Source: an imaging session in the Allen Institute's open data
# A seesaw among the inhibitory neurons of visual cortex, and how it tips during an hour with new pictures

Among 520 inhibitory neurons in one mouse's primary visual cortex, 28 ran against the crowd. When they became more active, the inhibitory cells near the cortical surface quietened, and when they fell back, the surface cells rose. The two groups traded places every few seconds, even while the same picture kept repeating.

The mouse was working with a new set of pictures, and the balance moved as the hour passed. The surface cells dominated at first. Over about twenty minutes they subsided and the small opposing group gained strength. In the same period, a slow rise of activity during gaps in the picture sequence, known mainly from mice viewing familiar pictures, grew from weak to prominent. A difference usually described between days appeared to be under way within one sitting.

## The circuit and the experiment

Cortical inhibitory neurons inhibit each other as well as excitatory cells. Parvalbumin cells provide fast inhibition near cell bodies. Somatostatin (SST) cells inhibit dendrites, and also other interneurons. Cells containing vasoactive intestinal peptide (VIP) and SST cells inhibit each other, and have complementary preferences: weak visual contrast for VIP cells, strong for SST cells (Millman et al., 2020, eLife). In auditory cortex, SST cells also tightly control the responses of interneurons in layer 1, the outermost layer (Abs et al., 2018, Neuron). Such wiring should let different kinds of inhibition compete.

In this five-month-old male mouse, inhibitory neurons of all classes were targeted with the calcium indicator jGCaMP8s. Eight planes, each 400 µm square, were imaged about eleven times a second, at depths from 32 to 302 µm, roughly layer 1 to the bottom of layer 2/3. One laser beam served the four shallow planes and another the four deep ones. Nothing marks which cell belongs to which class, so every class name given to a recorded cell below is an inference.

A natural picture flashed for 250 ms every 750 ms, and the mouse earned water by licking when it changed to another of eight pictures. Two hundred flashes were omitted at random. Five minutes of grey screen came before and after the hour-long task, and a short film, repeated ten times, ended the session. In this protocol the session introduces pictures different from those used in training. The mouse ran for 85% of the task.

Activity is given as ΔF/F, the percentage change in fluorescence from a fixed baseline for each cell, and differences are given in percentage points. Population fluorescence began to rise 30 to 40 ms after each recorded picture onset.

## 1. A small, late-responding group opposes the upper cells

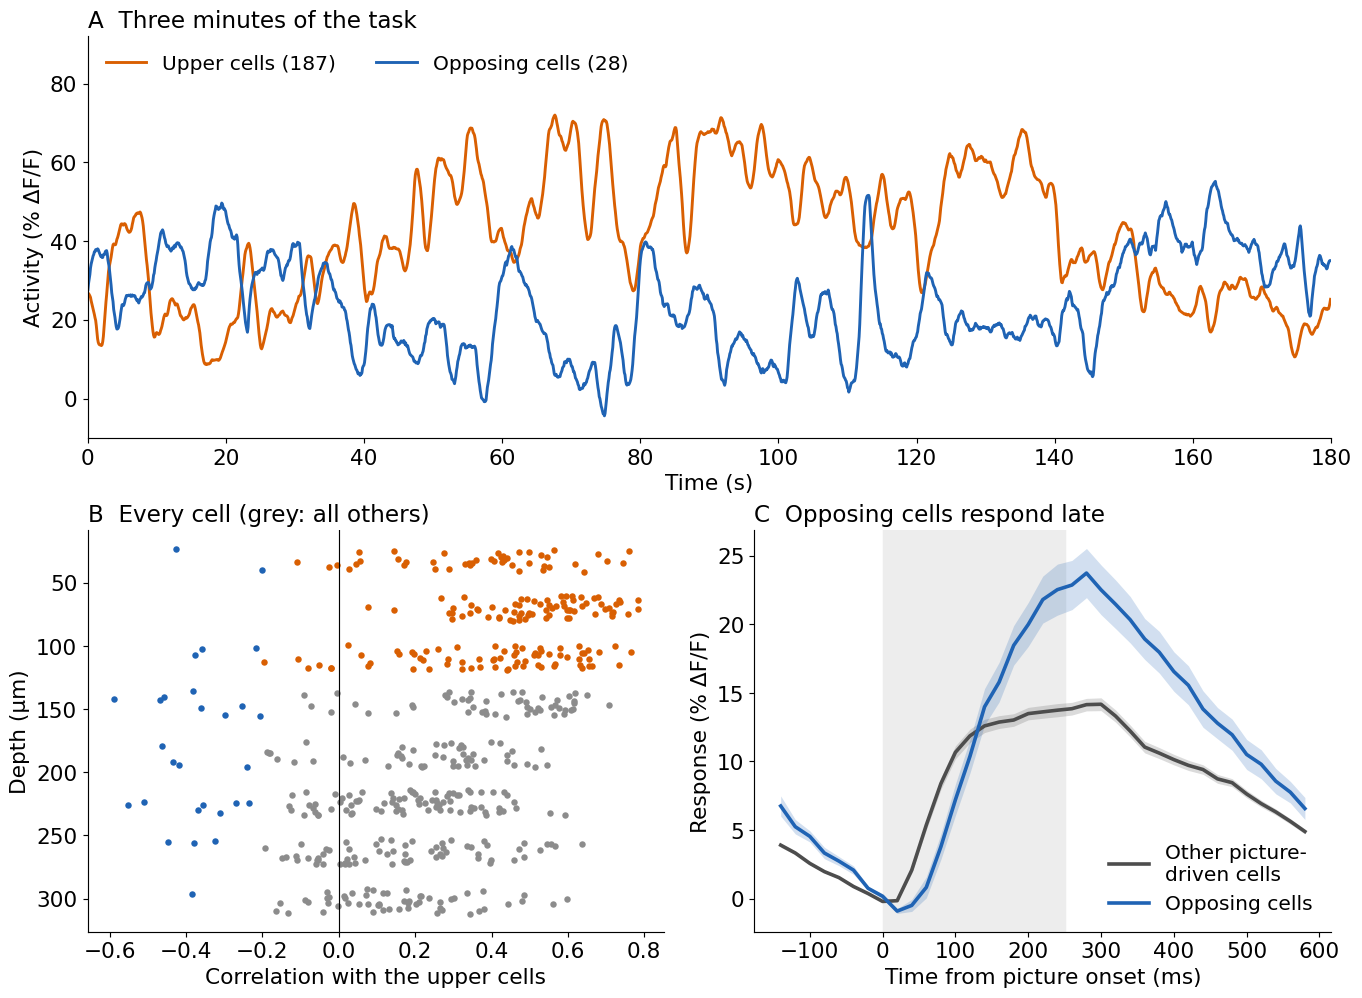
Most inhibitory cells waxed and waned together, most clearly in the top three planes, 32 to 109 µm deep. This shared fluctuation remained after allowing for the picture on the screen, running speed and time in the session. It was slow, losing half its self-similarity in about three seconds. Of all 520 cells, 323 followed it with a correlation above 0.2.

Twenty-eight cells, 5% of the total, did the reverse, with correlations below −0.2 and reaching −0.59. No cell passed that mark when the traces were shifted in time. I call these the opposing cells, and the remaining 187 cells of the top three planes the upper cells. The opposing cells were scattered across the field, and 22 of them lay between 109 and 224 µm deep. They are the far tail of a distribution, so their exact number depends on where the line is drawn.

During undisturbed repeats of a picture, the two group averages had a correlation of −0.71, and the same value held when cells were chosen on half the trials and tested on the rest. The opposition appeared with all eight pictures and in every quarter of the hour. It was weaker on the grey screen, at about −0.3 before the task and −0.44 after it, and faint during the film (−0.17).

Some of its strength could be optical. Each cell's signal is corrected for the glow of surrounding axons and dendrites, and too much correction would create false opposition. Yet with no correction at all, 25 of the 28 cells still ran against the upper cells during the repeats, and the group correlation was −0.39. That figure is probably an underestimate, because the surrounding glow itself follows the upper cells. On grey and during the film the uncorrected correlation was positive, so the seesaw is secure only during the task.

The opposing cells shared traits that played no part in choosing them. They responded late, reaching half their peak 136 ms after picture onset, against 79 ms in other picture-driven cells. They depended heavily on visual input: when a flash was omitted, 27 of the 28 fell and none rose. They were most active during the film and least active on grey.

Late responses and a need for strong visual input are what one expects of SST cells, whose excitatory inputs strengthen during sustained firing. My reading is that the opposing cells are mostly SST cells, and that the upper cells are largely their VIP and layer 1 targets. Neither group clearly led the other, however. A shared input that excites one and suppresses the other, perhaps linked to arousal, would produce the same seesaw.

## 2. The upper cells agree about which pictures matter

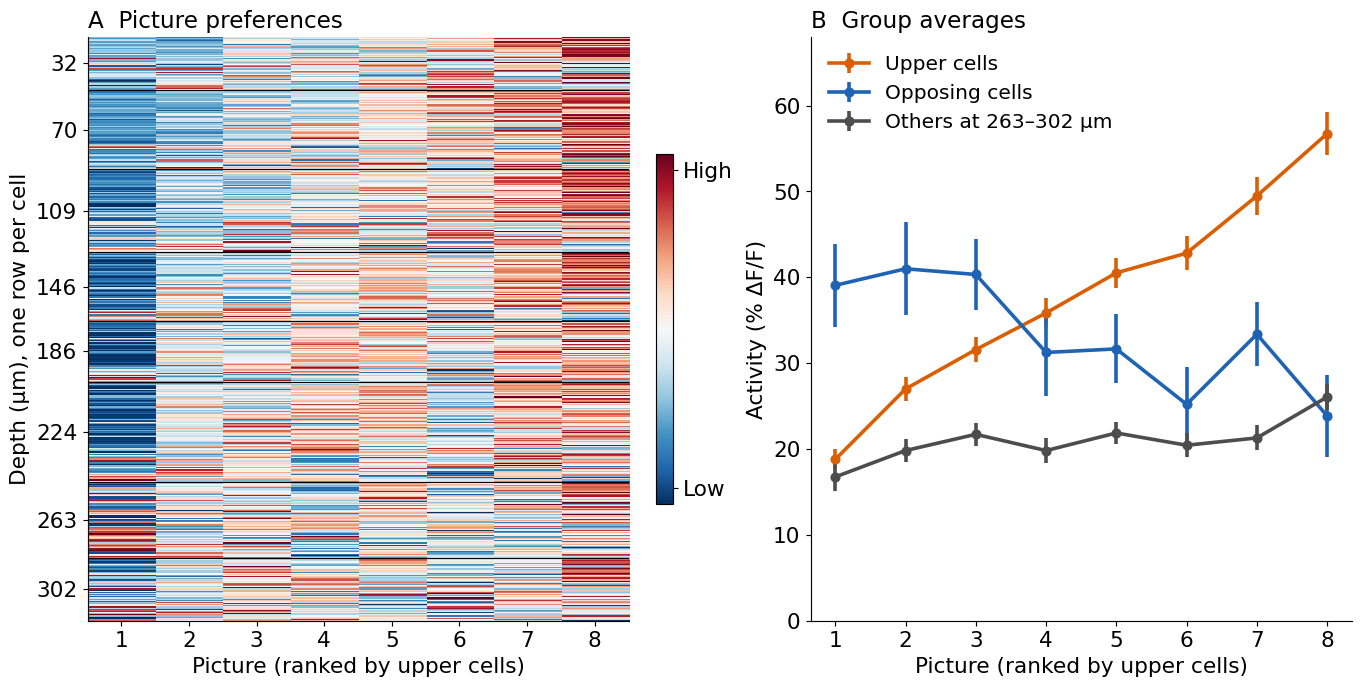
Sustained activity depended on which picture was repeating in 516 of the 520 cells. One picture was the favourite of 37% of all cells, and another was the least effective for 55%, where an even spread would give 12.5%. The upper cells averaged 57% ΔF/F with the first and 19% with the second, although the mouse ran slightly faster during the second. The gap held in every quarter of the hour and in uncorrected fluorescence.

This consensus weakened in the two deepest planes, although 30% of their cells still shared the common favourite. The picture that left most cells quiet was significantly better than average for 33% of cells at 263 and 302 µm, compared with 7% of the cells above them (15% and 4% without the correction for glow). The deep cells' varied preferences partly cancelled in the average.

The opposing cells ranked the pictures roughly backwards, with a correlation of −0.81 across the eight. This is weak evidence, since it shrank to −0.13 without the correction.

Moment-to-moment similarity also depended on position. Pairs of cells in the top three planes had a mean correlation of 0.18, and pairs in the bottom three 0.07. The gap roughly halved among cells of comparable signal quality, and also in uncorrected fluorescence. Sideways distance mattered modestly. For cells in different planes, correlation fell from 0.105 within 50 µm to 0.069 beyond 300 µm.

The upper cells thus behave like a broad sheet under partly common control. A plausible guess is that each picture sets their level according to how much contrast falls on this patch of the visual field, and hence how much SST inhibition it recruits. The pictures themselves were not available to test that.

## 3. The balance tips in the first twenty minutes

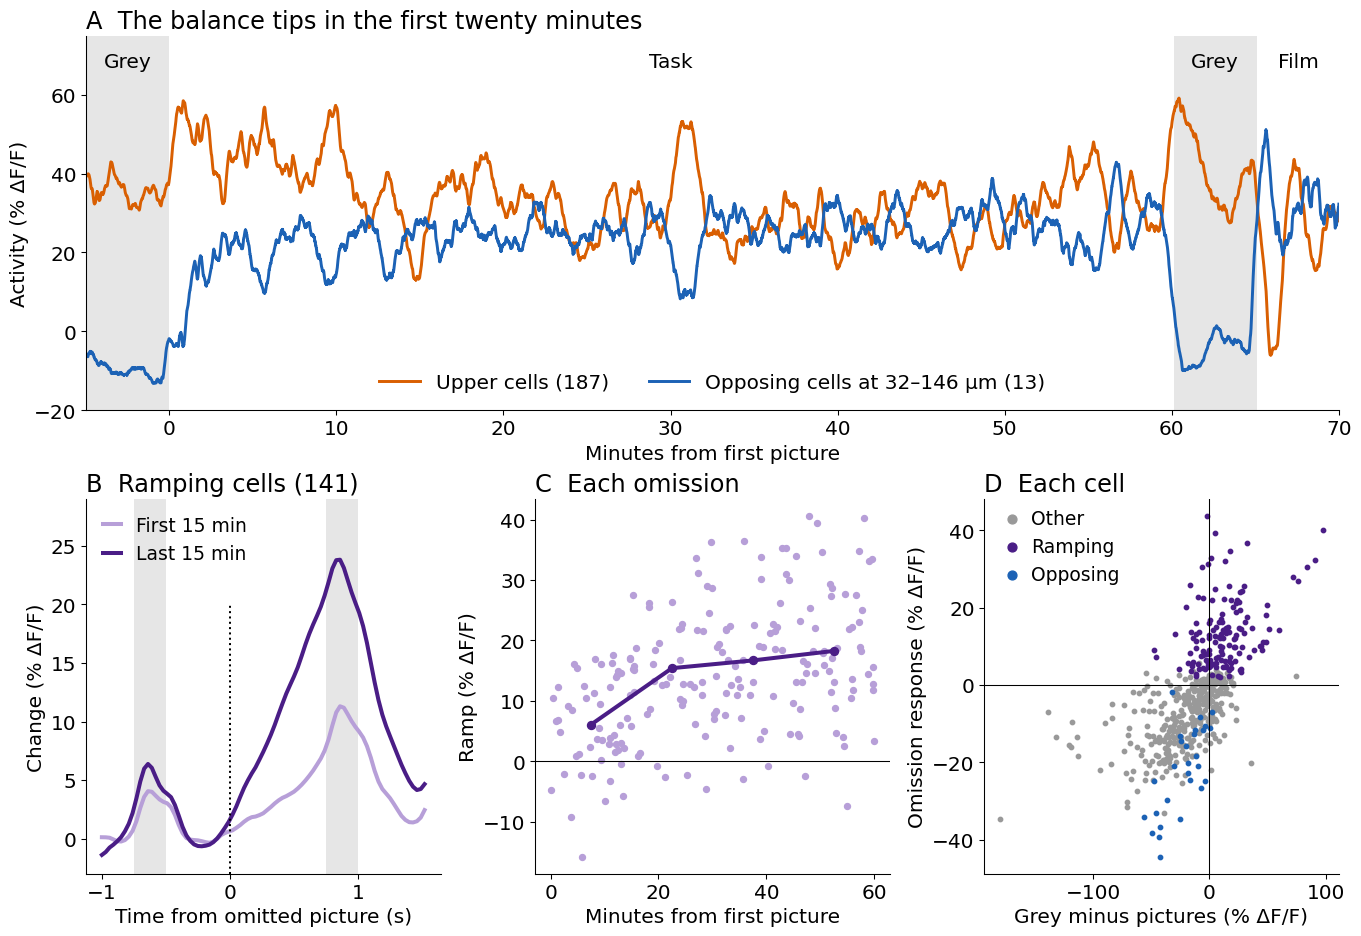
When the pictures first appeared, the upper cells climbed above their grey-screen level, while the opposing cells took about a minute to join in (panel A). During running, the upper cells averaged 51% ΔF/F in the first ten minutes, 34% in the third ten minutes and 36% in the last. The 13 opposing cells in the four shallow planes went from 16% to 26% to 29%. Eleven of them rose between the first and last ten minutes, and 134 of the 187 upper cells fell.

Fading dye or a moving focus explains this poorly. Cells lit by the same beam moved in opposite directions, the planes drifted by 3 µm at most, and both trends were present in uncorrected fluorescence. When the grey screen returned, the upper cells recovered to 44%, above their opening 38%, and the 13 opposing cells collapsed to within 5 points of where they had begun. Their earlier gain lay in sustained activity: the step added by each flash measured 17 points early and 15 late.

The 15 deeper opposing cells gained about 40 points, but much of that probably came from the microscope. Between the two grey screens, cells in the deep planes brightened by 30 points against 8 in the shallow planes, with an abrupt step exactly where one beam took over from the other.

Other work shows that SST cells in layer 4 of visual cortex become more active as a stimulus grows familiar over days (Hayden et al., 2021, Journal of Neuroscience). The shift here could be the first hour of a similar process, with growing SST inhibition pressing down on the upper cells. No familiar pictures were shown for comparison, so a general settling of arousal remains a serious alternative.

## 4. A ramp during missing pictures triples within the session

When a flash was omitted, 282 cells (54%) lost activity, as expected of cells deprived of their input. Another 141 (27%), about half of them upper cells, climbed steadily until the next picture arrived. These ramping cells made up 47% of the cells at 32 and 70 µm, only 14% between 146 and 224 µm, and 37% in a second concentration at 263 µm.

VIP cells are known to ramp like this with familiar pictures, both during omissions and between flashes, and to do so much less with novel ones (Garrett et al., 2020, eLife). Here the ramp grew within the new-picture session (panels B and C). Measured on omissions not used to choose the cells, it averaged 6.3 points in the first quarter of an hour, then 15.7, 17.0 and 18.5 in the following quarters. It grew under both beams, mostly within twenty to thirty minutes. With equal numbers of omissions, 56 cells ramped detectably in the first quarter and 126 in the last.

The same cells also began to climb in the ordinary half-second gaps, by 0.5 points in the first quarter and 3 in the last, while the further step after each flash stayed near 2.4 points. Locomotion did not explain the growth: on omissions with steady running and no licking, the ramp grew from 6 to 20 points. The mouse did become more successful, licking in time for 22% of changes in the first quarter and 54% in the last. Growing engagement and growing familiarity cannot be separated here.

## 5. The ramp looks like a return to the grey-screen state

It is tempting to read the ramp as the cortex noticing that a picture is missing. A simpler account fits much of it. The ramping cells were already very active on the opening grey screen, before the day's first flash. Comparing periods of running, they averaged 49% ΔF/F on that grey screen, 37% in the first five minutes of pictures, and 18% during the film. After the last flash they rose from 39% and stayed high for minutes, averaging 64%.

Across all cells, the preference for grey over pictures at the start of the session predicted the response to omissions, with a rank correlation of 0.68 (panel D), though only 0.28 among the ramping cells themselves. An omission gives each cell a little over a second of grey, and the cell seems to head towards its grey-screen level. Electrical recordings in this task point the same way: firing in visual cortex ramps through the moment of the missing picture without any break (Nitzan and Buzsáki, 2025, Science Advances).

The seesaw suggests a mechanism. Pictures drive the opposing cells, which hold the ramping cells down, and a gap releases them. Stronger inhibition would leave more to be released. In keeping with this, the 86 ramping cells of the shallow planes started their climb from 43% ΔF/F in the first quarter and 32% in the second, yet reached almost the same height, 48% and 50%. A deeper fall in the opposing cells did not reliably accompany a larger ramp on individual omissions, however, so this causal chain remains a hypothesis.

The mouse itself reacted mainly to the picture's return. It began licking on 11 of the 200 omissions, no more often than on ordinary repeats, but on 27% of the flashes that followed them, as though the old picture had changed. Ramp size did not predict these mistaken licks once time in the session was taken into account.

## 6. The cells register changes that the mouse fails to report

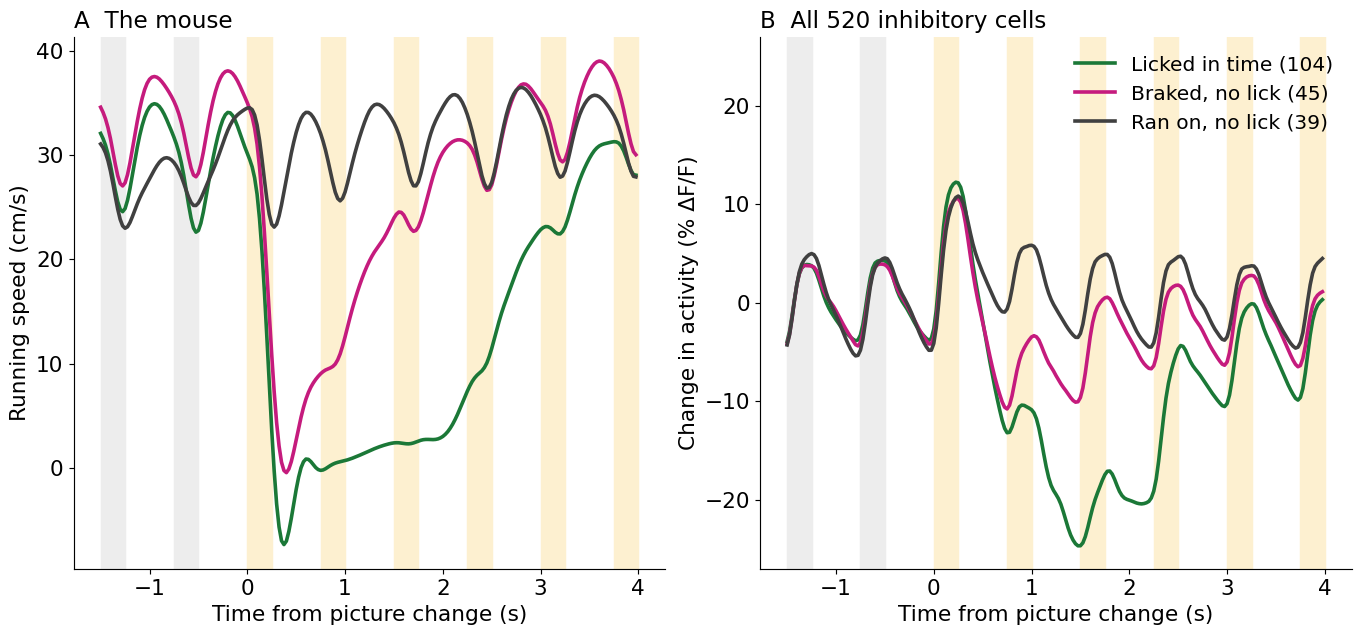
By its licks, this mouse was a poor performer, catching 113 of 290 changes (39%). Its legs suggest that it noticed far more. It slowed by about a quarter at every flash, but it braked to less than half speed on 82% of the changes it met while running, including 70% of the misses, against 9% of ordinary repeats. Braking began about 120 to 150 ms after the change, long before the typical successful lick at 615 ms. Of the 177 misses, 71 were followed by a lick that came after the 750 ms deadline but within 1.5 seconds.

The inhibitory cells registered the change whatever the mouse did. In the first 200 ms, a changed picture (yellow bands) raised their mean activity by 12.6 points, against 7.1 for the preceding repeat, and 350 cells showed a significant enhancement. The response was nearly the same on hits and misses, at 13.0 and 12.3 points. The population's early activity distinguished changes from repeats on 98% of held-out flashes, and flagged 96% of the missed changes. The enhancement probably reflects fresh excitatory inputs that have not adapted to the repeated picture. Since the signal was present on misses, the failures most likely arose later, in deciding or acting.

What followed did depend on behaviour. When the mouse stopped to drink, 87% of the cells lost activity, and the population fell by 18 points over the next two seconds. A brief brake without licking gave a fall of 5 points, and running on gave none. Long unrewarded stops after a change, most with late licks, gave 14 points, so water was not required. Stops between changes gave 8, and 19 spontaneous stops on the grey screen only 4. Stopping seems to matter most while the circuit is visually driven, in line with reports that the effect of locomotion on interneurons depends on visual context (Pakan et al., 2016, eLife).

## 7. Few silent cells, and three eccentrics

Hardly any cell ignored the screen. On held-out trials, 499 cells (96%) responded to the flashes of at least one picture, about nine in ten with a rise. The surrounding glow responded too, but 88% of cells kept their response across a plausible range of corrections for it. Responses also persisted in the 45 flashes the mouse watched while standing still. Truly silent cells may be too dim to find, so these fractions describe the visible population.

Three cells stood out. One, 70 µm deep, was a striking case of the early surge. It sat at 2% ΔF/F on the opening grey screen, leapt to 134% for the first two minutes of pictures, and averaged 13% in the second half of the task. Another, at 224 µm, was sharply selective for an inhibitory cell, reaching 113% with one picture and no more than 44% with any other. It may sample a small set of similarly tuned excitatory neighbours.

The third, in layer 1 at 32 µm, behaved like a switch. It was near baseline for 93% of the task, but jumped to plateaus of around 90% ΔF/F that typically lasted six seconds. Its longest began just as the flashes ended and lasted 107 seconds, though it also held plateaus of up to 41 seconds before any picture had appeared. Neurogliaform cells, a type common in layer 1, can keep firing after their input has stopped (Suzuki et al., 2014, Frontiers in Cellular Neuroscience). Whether this cell was doing that is a guess.

## What the session adds

In this one mouse, the upper inhibitory cells and a small, slower group lying mostly beneath them moved in opposite directions over seconds and over the first twenty minutes of pictures. The omission ramp grew as that balance shifted, and it behaved largely like a release from picture-driven suppression. If the SST interpretation is right, familiarity may begin to change which interneurons control the upper cortex within tens of minutes. Two tests would settle much of this: identifying the 28 opposing cells by their genes, and showing a second set of new pictures at the end of the hour to see whether the balance tips back.

